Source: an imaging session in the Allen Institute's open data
# Fast motion excites a few deep cells and quietens the cells above them in layer 2/3 of mouse visual cortex

In this patch of primary visual cortex, a fast-moving pattern has opposite effects on cells about a tenth of a millimetre apart in depth. About twenty excitatory cells, nearly all in the deepest planes, respond strongly and on almost every trial, each to its preferred direction. The cells above them drop to a quarter of their resting activity. When the motion stops, a scattering of cells at all depths fires briefly.

Resting activity belongs largely to another small group. These cells are busy in front of a blank screen, busier when the mouse fidgets, and nearly silent in front of a bold pattern. Strong stimulation here adds little to total activity. It changes which cells are active, and it loosens the hold of the animal's state on the population.

## The circuit and the experiment

Layer 2/3 pyramidal cells receive visual input largely through layer 4, excite one another, and send their output to other cortical areas. Inhibitory interneurons keep their firing sparse. Somatostatin interneurons inhibit the pyramidal cells, and VIP interneurons, which become active with arousal, inhibit the somatostatin cells. No interneurons were recorded here, so every statement about inhibition below is an inference.

The mouse was a 101-day-old female whose Cux2-lineage excitatory cells carried the calcium indicator GCaMP6f. A two-photon microscope followed eight planes, 75 to 250 µm deep and 400 µm wide, about 9.5 times a second for an hour. The mouse had no task. She watched drifting stripes (gratings) in eight directions, each shown for 2 s with 1 s of grey between. Contrast blocks varied contrast from 5 to 80% at a drift rate of 1 Hz. Speed blocks varied the rate from 1 to 15 Hz, or 25 to 375 degrees per second, at 80% contrast. The two kinds alternated, twice each, with 25 scattered blank trials and six minutes of grey screen midway. She ran for only 2.5% of the session and otherwise sat or fidgeted.

Of 650 distinct cell bodies, 470 produced at least ten clean calcium transients, and these are the cells described. Of them, 289 (61%) distinguished among the gratings. "Activity" means the fractional rise in fluorescence (ΔF/F) during transients, averaged over time and cells. It is small because most cells are silent most of the time. "Neuropil" is the surrounding mesh of axons and dendrites, whose glow pools many neurons. Bands and error bars in the figures are standard errors.

## Fast motion divides the layer by depth

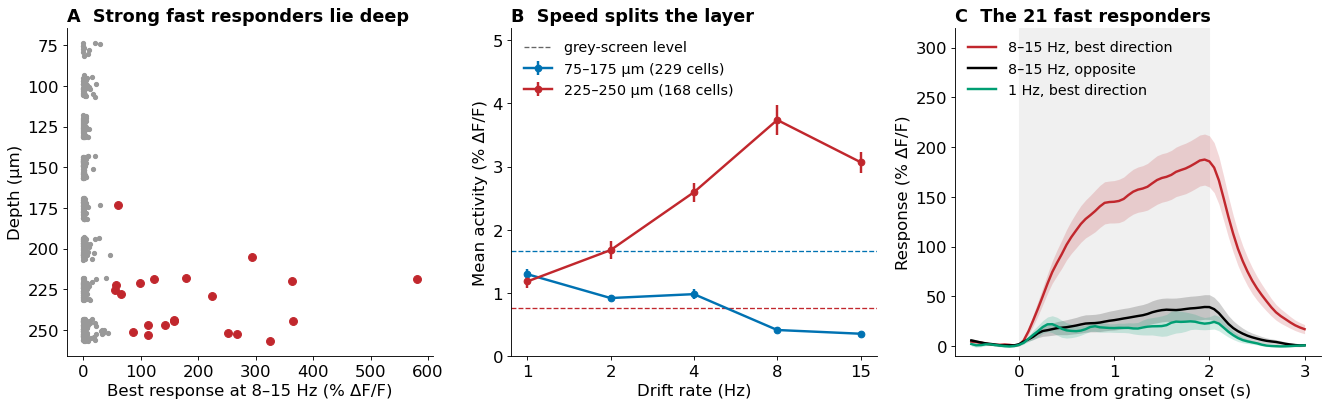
At 1 Hz, the upper cells (75–175 µm) and the deep cells (225–250 µm) were about equally active, at 1.3% and 1.2%. With rising speed they parted. Deep activity tripled to 3.7% at 8 Hz. Upper activity fell to 0.4% at 8–15 Hz, far below its grey-screen level of 1.7%. Cells at 200 µm declined by about a third. The split appeared in both speed blocks and in both still and moving trials.

A few cells made the difference. Twenty-one cells exceeded 50% ΔF/F for their best fast grating. Nineteen were among the 168 deep cells, one lay at 200 µm and one at 175 µm. None was among the 177 cells at 150 µm or shallower. The typical one reached about 160% ΔF/F on trials not used to pick its best stimulus, and fired on 96% of presentations of its preferred fast motion. The opposite direction, or the same direction at 1 Hz, typically drew only about 7% as much, though a few less selective cells raise the averages in the figure. Their fluorescence, on average, kept climbing throughout the two seconds. On the grey screen they were almost silent.

These 19 cells supplied 85% of the deep activity during fast motion. The other deep cells declined with speed, though only by about a third. So most of the column is quietened by fast motion, and a small deep minority escapes. The neuropil showed the same gradient. Late in a grating, fast motion left it about 1% dimmer than slow motion did at 75–150 µm, and 0.4% brighter at 250 µm.

The quiet in the upper planes had two parts. Nine-tenths of the drop from the grey-screen level came from about 30 cells that were busy at rest, and strong gratings largely switched these off at any speed. The other upper cells were excited by slow gratings and lost that response as speed rose.

Other work has shown that responses grow larger and more direction selective from upper layer 2 towards layer 4 (O'Herron and colleagues, eNeuro, 2020, using one slow drift rate). In this mouse the contrast between depths depended heavily on speed. A plausible explanation is that the deep cells receive fast input directly from layer 4 or the thalamus, while the rest of the column receives mainly the inhibition that this input recruits. Cux2 also labels layer 4, so some of these cells could belong to its upper edge. Fourteen of the 19 lay in one third of the field, as might happen if the planes cut the layers at a slant. The fast responders are not obviously the cause of the quiet above them: directions that drove them hardest did not suppress the upper cells more.

## The end of a grating brings a dip or a burst

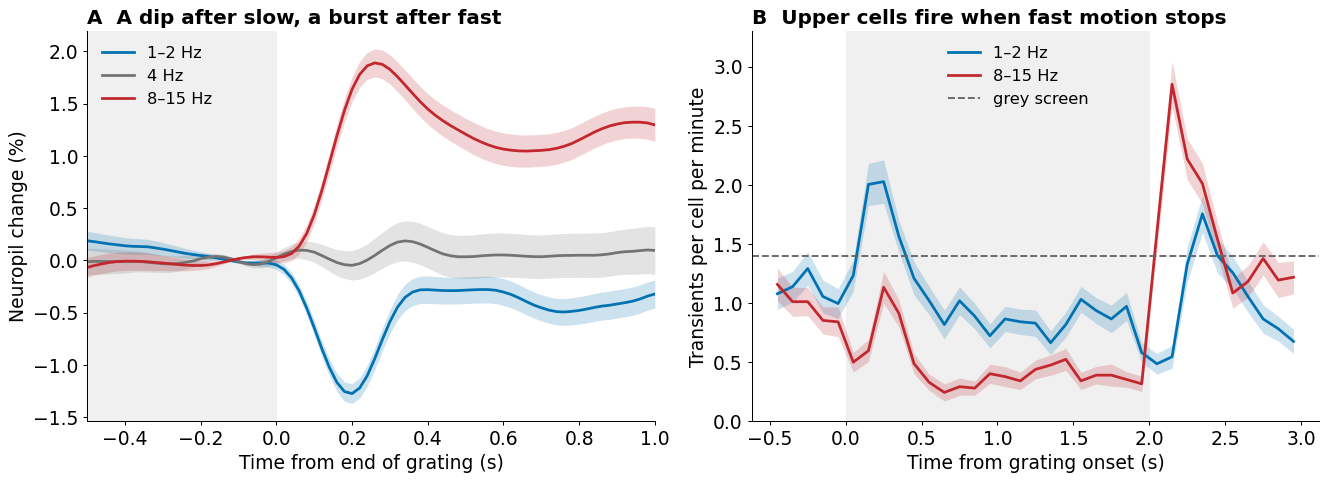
When a 1–2 Hz grating vanished, the neuropil dipped by about 1.3%, reaching bottom 0.20 s later and largely recovering by 0.35 s. When an 8–15 Hz grating vanished, it jumped by about 1.9%, peaking after roughly 0.25 s. At 4 Hz there was no net change. Single trials followed this rule about 80% of the time. It held at every depth, for every direction, and whether or not the mouse moved.

Cell bodies took part. Upper cells began 0.4 transients per minute late in a fast grating, and between 2 and 3 per minute in the 0.3 s after it ended. That exceeds both their grey-screen rate of 1.4 and their rate at the grating's onset, 0.85. For these cells, the end of fast motion was a bigger event than its start. Deep cells reached a similar rate at the offset. Large transients alone showed the same jump, which makes stray neuropil light an unlikely source. After slow gratings the cells rebounded more weakly and about 0.2 s later.

The burst was sparse. It recruited about six of the 470 cells each time, against three in an equal stretch of grey screen, and the upper cells' mean ΔF/F stayed below its resting level. Cells that preferred fast motion supplied only 5% of the burst. It also said little about what had been shown: only 3 of the 70 cells that brightened at the offset were selective for the preceding direction.

This looks like release from a broad inhibition that ends promptly with the stimulus, although an unmeasured step in screen brightness could contribute. Why slow gratings do the opposite is a guess. A slow grating dwells long enough to leave a brief striped afterimage, so its removal may be one more visual event that recruits inhibition. A fast grating should average to grey and leave no such trace.

## Strong contrast switches off the cells that are active at rest

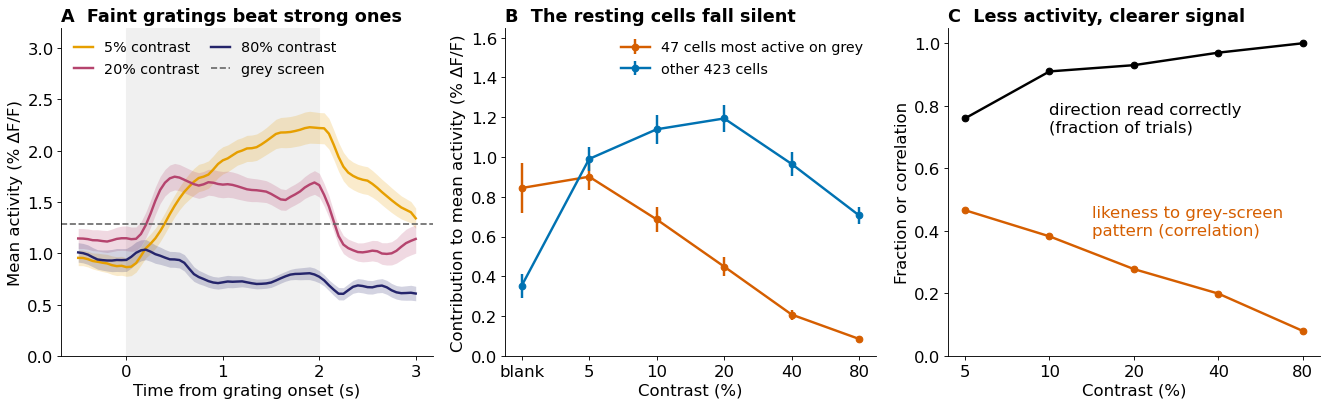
In the contrast blocks, the faintest grating produced the most activity: 1.89% at 5% contrast, against 0.79% at 80% contrast and 1.20% on blank trials. About 27 cells were active during a faint grating and 16 during a strong one. Ninety cells significantly preferred 5–10% contrast to 40–80%, and only 24 preferred the reverse. Faint gratings beat strong ones in both contrast blocks, all eight planes and all eight directions, in the still mouse, and in uncorrected fluorescence. The population's fall below its resting level was less general, and did not occur in the speed blocks.

A preference for low contrast is known in these cells. Millman and colleagues (eLife, 2020) found it in layer 2/3, along with VIP cells that respond at low contrast and somatostatin cells that respond at high contrast. This session shows how much of that preference can be the removal of resting activity.

The 47 cells most active on the long grey screen, a tenth of the population, produced 70% of the activity there. They produced the same share on the separate blank trials. A 5% grating left them about where they were (8.4% on blanks, 9.0% with the grating). Each further step of contrast lowered them, down to 0.85% at full strength, and 45 of the 47 lost more than half their resting activity. The figure shows their contribution to the mean of all cells, a tenth of these values.

The other 423 cells, as a group, were truly excited by faint stripes. They rose from 0.39% on blanks to 1.10% at 5% contrast, peaked at 20% contrast, and then declined too. The 24 cells that preferred strong contrast contributed only 1% of resting activity.

Timing suggests that excitation is overtaken by inhibition. The neuropil took 0.39 s to reach half its peak at 5% contrast, and then stayed up. At 80% it took under 0.2 s, but fell below its starting level within about a second. Somatostatin cells recruited by a large, strong pattern are a likely source of that delayed suppression.

## Faint gratings leave the resting pattern in place

The pattern of which cells were more and less active on the grey screen was still evident under 5% gratings, with a rank correlation of 0.47. The likeness fell at every step of contrast, to about 0.1 at 80%. Noise does not explain the fall, since the strong-contrast pattern repeated between blocks at least as well as the faint one (0.63 against 0.54). The likeness reflects resting activity that carried on under the grating. Blank trials gave much the same correlation, about 0.5, and what a faint grating added to each cell bore almost no relation to that cell's rank at rest.

As activity fell, the message became clearer. The direction of a grating could be read from the cells on 76% of held-out trials at 5% contrast, and on virtually all at 80%, where chance is 12.5%. Cells kept their orientation as contrast changed: 63 of the 68 that were tuned at both extremes preferred the same one. Contrast mainly altered how strongly each cell took part.

At rest, cell bodies were only loosely coordinated, with a mean pairwise correlation of 0.006. Cells that shared an orientation preference for faint gratings were slightly more correlated than cells with orthogonal preferences (about 0.01 against 0.004). A similar, somewhat smaller difference appeared for preferences measured at higher contrasts. Preferential wiring between similarly tuned cells, well established in other work, may leave this faint trace.

## In stillness the whole column pulses about once a second

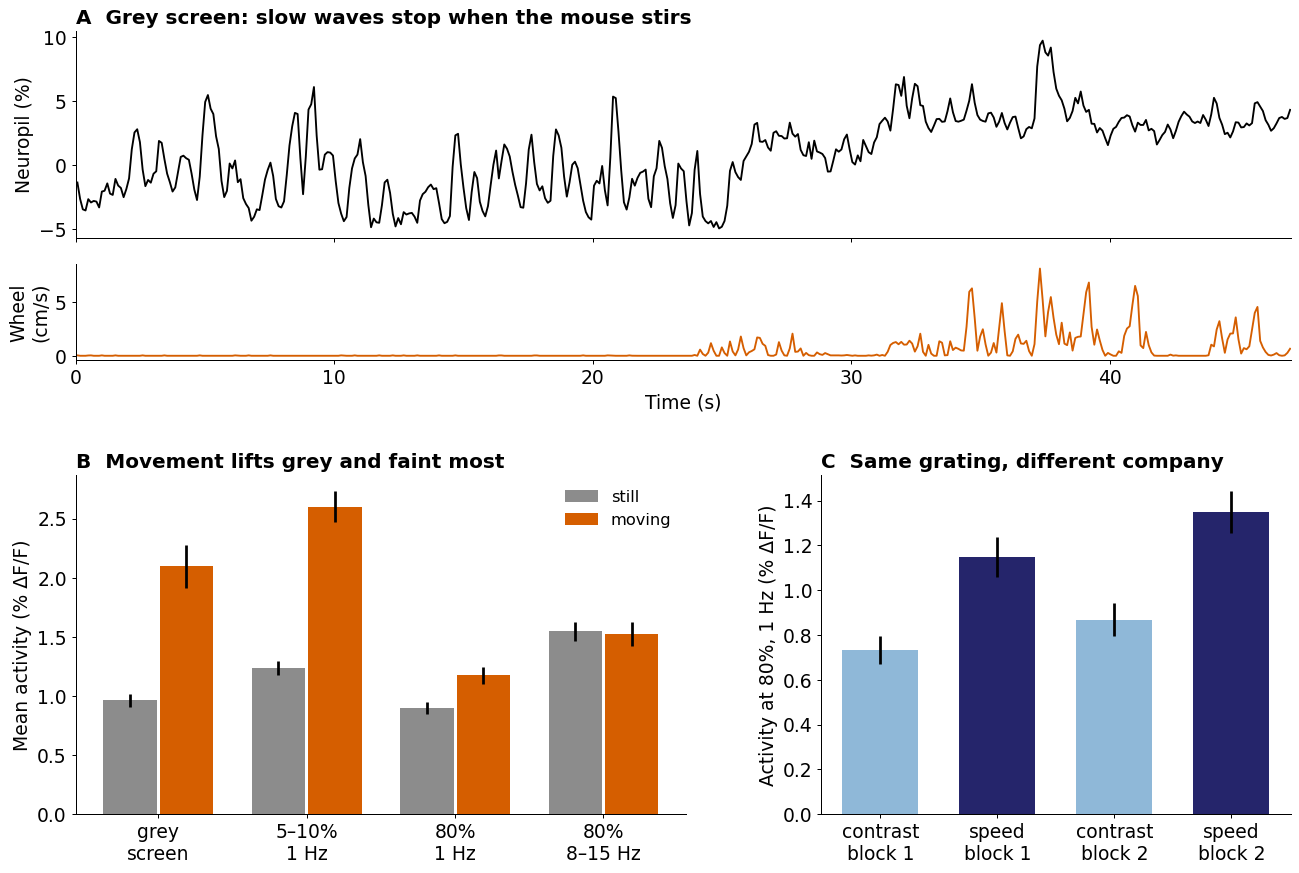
When the mouse had sat motionless before the grey screen for more than 20 s, the neuropil showed slow, irregular waves at about 1 Hz. Fluctuations in this range were more than twice as large as just after a movement (1.28% against 0.57%). The waves were nearly simultaneous at all eight depths, and opposite sides of the field followed each other with correlations above 0.9. In the example shown, they stopped within about a second of the first small turn of the wheel. Long stillness also brought waves during the grating blocks, though smaller ones.

Cells kept time with the waves. Eighty percent of transients began in the half of the cycle covering the rise and crest. Yet each wave recruited only about seven of the 470 cells.

Rousing hardly changed the population's rate of transients, which stayed near 1.2 per cell per minute. It lengthened the transients, from 0.85 to 1.4 s on average, and it acted mostly on the resting cells, whose transients also became about 70% more frequent. The tenth of cells most active on blank trials rose from 2.7% in deep stillness to 12.7% around movements. The remainder rose only from 0.5% to 0.7%.

The waves resemble the alternating active and silent states known from drowsy cortex. Their silent phases would cut short any sustained firing, and arousal would remove those interruptions. With no pupil or electrical measurements, drowsiness remains an interpretation, based on about two minutes of deep stillness. Mice of this genotype occasionally show epileptiform events (Steinmetz and colleagues, eNeuro, 2017). The modest size of these waves and their dependence on stillness favour an ordinary brain state, and the dataset's own screening flagged no such events.

## Fidgeting doubles faint responses but does not raise fast ones

The wheel moved on 41% of trials, typically at only 0.6 cm/s. That was enough to accompany a 2.2-fold rise in grey-screen activity and a 2.1-fold rise under faint gratings (95% interval 1.8 to 2.4). Movements slower than 1 cm/s still gave a factor of 1.8, so running was not required. For 80% gratings at 1 Hz the factor was 1.3. For fast gratings it was 0.99 (0.83 to 1.16), a value set largely by the 21 fast responders.

Part of this decline reflects which cells were active. With movement, the resting cells tripled their activity under faint gratings and still more than doubled it under strong, slow ones. But strong contrast cut their share of the total from about 40% to about 10%.

The same cells could also show both behaviours. Deep cells that preferred fast motion were 1.7 times more active with movement when the grating was faint, and unchanged when it was fast, although those gratings came in different blocks. The decline was not smooth. Movement still doubled the population's activity at 40% contrast, and raised it 1.5-fold at 4 Hz.

A likely mechanism is that arousal engages VIP cells and lifts inhibition, which matters most when visual drive is weak. Millman and colleagues found that running enhances low-contrast responses in this layer. Here a comparable effect came with mere shifting on the wheel. Cells driven hard by fast motion may have little room left to rise, although saturation of the indicator could also hide an increase.

## The same grating does more in the speed blocks

One stimulus, 80% contrast at 1 Hz, appeared in both kinds of block. Ordinary contrast adaptation predicts a weaker response in the speed blocks, where every grating is strong. The cells did the opposite. Across the four blocks in order, activity was 0.73%, 1.15%, 0.87% and 1.35%, about 55% higher in the speed blocks. There it roughly matched the grey-screen level.

The mouse moved on a similar share of these trials in every block (40–44%), and the zigzag remained when she was still. Leftover calcium from a preceding fast grating explains only a part. Newly started transients were also about 40% more frequent, and most of the increase remained when the preceding grating was slow.

Time is harder to exclude. Each speed block came second in its half of the session, so a slow build-up that reset during the six minutes of grey would give the same zigzag. Much of the rise was indeed gradual, from 0.8% at the end of the contrast blocks to 1.05% in the first four minutes of the speed blocks and 1.3% thereafter.

One guess is that continual strong stimulation wears down the suppression more than the excitation. Interneurons do adapt, and some pyramidal cells become more responsive as a result (Heintz and colleagues, Nature Communications, 2022). Another is that a run of slow gratings selectively fatigues the inputs that carry slow motion. There was also a sign of ordinary adaptation: within contrast blocks, each doubling of the previous grating's contrast lowered the next response by about 4%. With only four blocks in a fixed order, this is the most tentative of the findings.

## What the column seems to do

In this one mouse, layer 2/3 moved between two ways of working. With little on the screen, a minority of cells carried sustained activity that followed the animal's state, and faint patterns were added on top. With strong input those cells fell quiet, and a sparse, precise set took over. When the motion was fast, that set lay deep, and the upper cells stayed largely quiet until it ended. If shared inhibition produces the handover, silencing somatostatin cells should keep the resting cells active under strong gratings and shrink the burst that follows fast motion.

